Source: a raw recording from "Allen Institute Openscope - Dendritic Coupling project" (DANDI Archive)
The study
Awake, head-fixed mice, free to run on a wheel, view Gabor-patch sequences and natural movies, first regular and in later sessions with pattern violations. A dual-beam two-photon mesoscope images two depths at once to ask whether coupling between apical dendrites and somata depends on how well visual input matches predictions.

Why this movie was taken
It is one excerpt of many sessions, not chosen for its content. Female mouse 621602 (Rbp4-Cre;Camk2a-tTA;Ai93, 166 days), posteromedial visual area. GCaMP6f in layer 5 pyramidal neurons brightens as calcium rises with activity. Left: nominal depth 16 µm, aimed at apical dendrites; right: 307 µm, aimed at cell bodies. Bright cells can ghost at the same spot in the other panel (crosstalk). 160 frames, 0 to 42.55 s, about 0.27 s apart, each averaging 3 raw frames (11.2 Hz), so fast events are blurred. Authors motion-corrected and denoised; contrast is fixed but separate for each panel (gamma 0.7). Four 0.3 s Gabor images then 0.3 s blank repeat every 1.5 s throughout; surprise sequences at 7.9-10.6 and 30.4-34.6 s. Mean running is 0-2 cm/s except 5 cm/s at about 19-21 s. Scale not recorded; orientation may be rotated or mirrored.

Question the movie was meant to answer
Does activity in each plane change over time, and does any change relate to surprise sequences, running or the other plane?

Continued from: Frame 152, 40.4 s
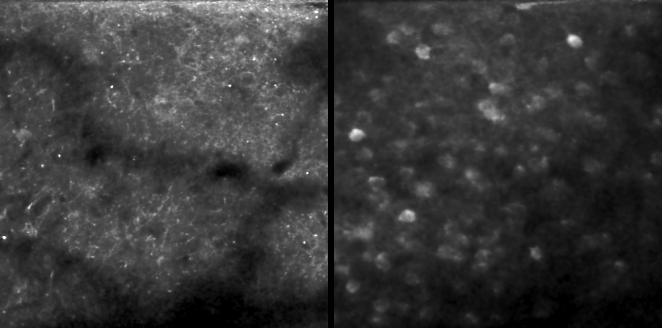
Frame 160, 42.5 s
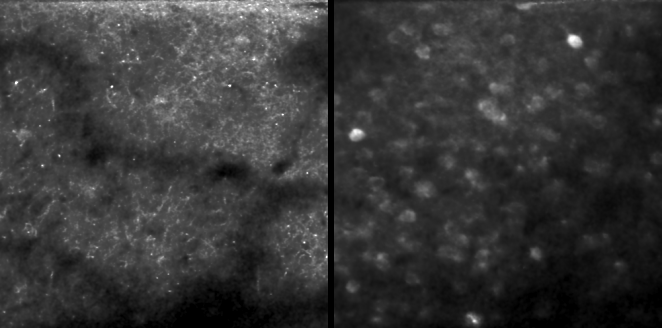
Layer 5 ends the recording as it ran throughout, with brief bursts passing between neurons during regular images and little running. The soma that jumped at 40.1 s returns to a faint ring by 41.2 s. A diffuse soma near the field edge peaks at 40.7 s, and the tuft segments nearby, already lit at 40.4 s, fade with it by 41.2 s; a shared parent is possible, although the soma's weaker transient at 35.3 s left them dark. A partly imaged edge soma lights at 41.2 to 41.5 s. The compact structure beside the ring-shaped cell, a possible trunk, flashes at 41.7 s with another soma, and both have weakened by 42.3 s.

A soma low in the field then brightens through 42.5 s as the recurring edge tuft cluster begins to light again, with no bright soma below. The neuron that burst at 14.2, 25.4, 29.4 and 37.5 s brightens once more at 42.5 s, probably with renewed spiking.

Activity thus changes constantly in both planes and sometimes pairs across them, but this excerpt shows no consistent link to surprise, and one running bout cannot establish an effect of running.

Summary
Layer 5 neurons combine local and feedforward drive near their somata with tuft input in layer 1. Somatic spikes can invade the tuft, and from other work tuft calcium spikes can promote bursts; GCaMP6f reports both. Throughout the movie, brief bursts pass between scattered cells: somata brighten over one to a few frames, sometimes saturate with proximal processes visible, then mostly clear calcium within about a second. Strong examples come at 6.7 s, before any surprise, and at 9.1 s and 10.2 s, during the first surprise window. Several cells burst repeatedly; the 9.1 s cell does so again at 38.8 s without surprise. Tuft calcium appears as short branch segments, with wide recruitment at 7.8 to 8.0 s and, late in the running bout, at 20.9 to 21.4 s. Most segments have no bright soma below, since a tuft can spread far from its soma or belong to an unimaged cell. One edge cluster lights at least five times that way. A few soma and tuft pairs recur together. Quieter spells occur around 24 s and during much of the second surprise window. Staggered bursts continue to 42.5 s.

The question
Partly. Activity clearly changes in both planes, as 0.0, 9.1, 20.9 and 30.2 s show. A link to surprise is not shown: the first window (7.9 to 10.6 s) is among the busiest stretches, with about twice the average active area in both planes, but the tuft event starts with the window's first image, and the second window (30.4 to 34.6 s) has only about half the average. Another surprise session from this mouse and two from other mice show no consistent rise either. Running coincides with recruitment: mean calcium in both planes peaks at 21.4 to 21.7 s. A session without violations from this mouse also peaks about two seconds after a brief run, so an arousal effect is plausible, but two bouts cannot establish it. The planes rise and fall together (correlation about 0.6 with crosstalk positions excluded, strongest at zero lag). Cell-specific pairing is rarer; 30.2 s is the clearest frame, because the branches lie away from the soma's crosstalk position. Frame averaging hides whether dendrite or soma leads.

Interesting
1. Three somata share repeated events with offset tuft segments: one at 28.4 and 30.2 s, one at 5.6 and 26.0 s, and one at 7.8, 30.5, 32.6 and 38.8 s. Shared parents are probable (moderate confidence). The first soma also brightened near 6.2 s with its branches dark, as expected if weaker somatic events fade before the tuft (PMC6974354). Tracing trunks through a z-stack and correlating traces across the session, after crosstalk removal, would test this.

2. Tuft calcium hands over between branch groups (8.0 to 9.1 s and 21.1 to 21.4 s). This could mean branch-specific spikes or different parents; I favour different parents (moderate confidence), since sibling tuft branches were highly correlated in visual cortex (PMC6974354). Sparse labelling with faster tuft imaging, or local NMDA-receptor block, could separate them.

3. One soma stays bright throughout, has an unusually slow tail after its 1.1 s burst, and shows no clear dark nucleus even after about 9 s, when it hardly saturates the display. It may express excess indicator that buffers calcium and fills the nucleus; nucleus-filled GCaMP neurons can have slower transients (PMC9699699). Confidence is low to moderate, since a focal plane missing the nucleus could look the same. A z-stack, cell-attached recording and histology for nuclear GCaMP would test this.

